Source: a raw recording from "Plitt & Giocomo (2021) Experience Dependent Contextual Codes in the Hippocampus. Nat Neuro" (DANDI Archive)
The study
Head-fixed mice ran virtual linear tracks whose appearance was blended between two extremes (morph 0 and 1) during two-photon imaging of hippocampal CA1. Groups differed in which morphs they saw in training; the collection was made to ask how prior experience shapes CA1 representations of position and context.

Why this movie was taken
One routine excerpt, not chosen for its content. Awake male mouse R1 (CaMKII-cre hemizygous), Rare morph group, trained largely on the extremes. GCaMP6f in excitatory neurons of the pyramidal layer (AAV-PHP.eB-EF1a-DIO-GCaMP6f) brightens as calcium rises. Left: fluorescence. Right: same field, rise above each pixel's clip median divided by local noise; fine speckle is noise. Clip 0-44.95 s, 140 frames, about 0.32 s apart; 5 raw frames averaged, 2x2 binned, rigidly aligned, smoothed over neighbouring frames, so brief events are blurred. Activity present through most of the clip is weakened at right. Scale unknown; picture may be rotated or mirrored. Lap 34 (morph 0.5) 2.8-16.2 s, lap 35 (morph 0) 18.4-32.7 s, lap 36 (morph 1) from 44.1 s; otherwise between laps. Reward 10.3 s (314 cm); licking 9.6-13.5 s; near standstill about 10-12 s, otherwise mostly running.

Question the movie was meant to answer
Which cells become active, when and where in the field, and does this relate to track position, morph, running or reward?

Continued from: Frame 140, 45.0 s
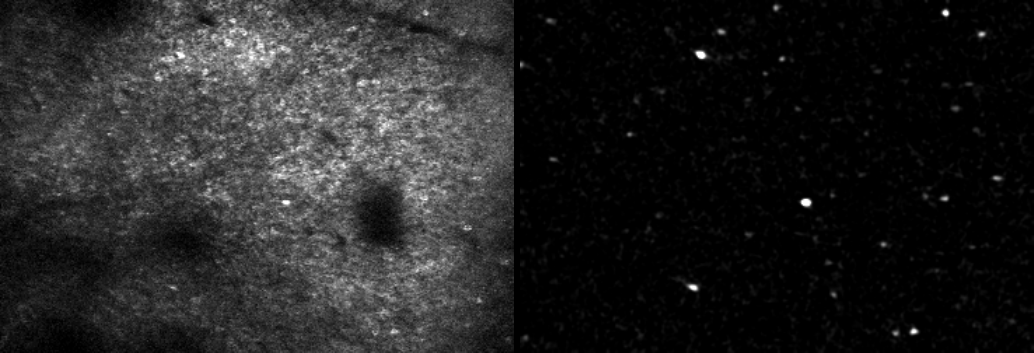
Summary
CA1 pyramidal neurons integrate CA3 and entorhinal input and fire in brief bursts, which GCaMP6f reports as brightening that fades over about a second. Over 45 s, roughly ten scattered somata at a time lit up and gave way to mostly different ones. This relay began before the morph 0.5 track, recruited a distinct set at its start (2.9-4.5 s) and continued to the reward zone. Activity fell to almost nothing at the reward stop (about 11-13 s) and returned from 13.6 s as the mouse moved off. A largely different relay ran through morph 0 (18.4-32.7 s), then continued off-track while the mouse ran at 37-55 cm/s. It thinned near 42-43 s. At morph 1 onset (44.1 s) much of the morph 0.5 start set fired again, in similar order. In other work, inputs selective for position drive place cells in turn, which is the likeliest account of the on-track activity.

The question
Largely, for the track start. Eleven of fourteen sites active by 45 s had fired within two seconds of lap 34's start, against two for lap 35, so early-track activity is reproducible and depends on the lap's context: morph 0.5 resembled morph 1, not morph 0. This rests on one lap each and 0.9 s of morph 1, and scene onset could contribute. CA1 remapping with the degree of environmental change is reported elsewhere [PMC10120768]. Further along, four cells fired within 30 cm of the same position in morphs 0.5 and 0, a number not clearly above chance. Active cells are scattered, with no clear clustering. The relation to running is suggestive: CA1 was nearly silent at the stop despite licking, but in another recording from this mouse several cells fired at a reward stop, so silence is not obligatory. Reward recruited no large group; one cell at the field edge brightened from about 10.3-10.7 s, peaking near 12 s.

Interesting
First, a blended track opened with the ensemble of one familiar extreme. That could be a discrete choice between two stored maps, as training on extremes might favour, or chance similarity between two laps. I am confident the cells repeat, less so of the reason. Comparing start ensembles across many laps of each morph would test it.

Second, one cell in the brightest part of the layer fired between laps near 1.0, 34.9 and 41.4 s (weakly at 38.8 s) and stayed quiet throughout laps 34 and 35. It could mark being off the track, or burst intermittently there; it does not keep a fixed time, and it skipped the short gap at 16-18 s. Aligning it to many gaps would help. The long gap followed an unrewarded lap, so it was probably a timeout.

Third, a site near the side was strong before reward in lap 34 (9.4-10.3 s) and just after lap 35 ended (33.3 s). It may be one neuron whose field shifts with context, or one signalling reward approach or lap end; confidence is low. Aligning its activity to position and reward over many laps would test this.

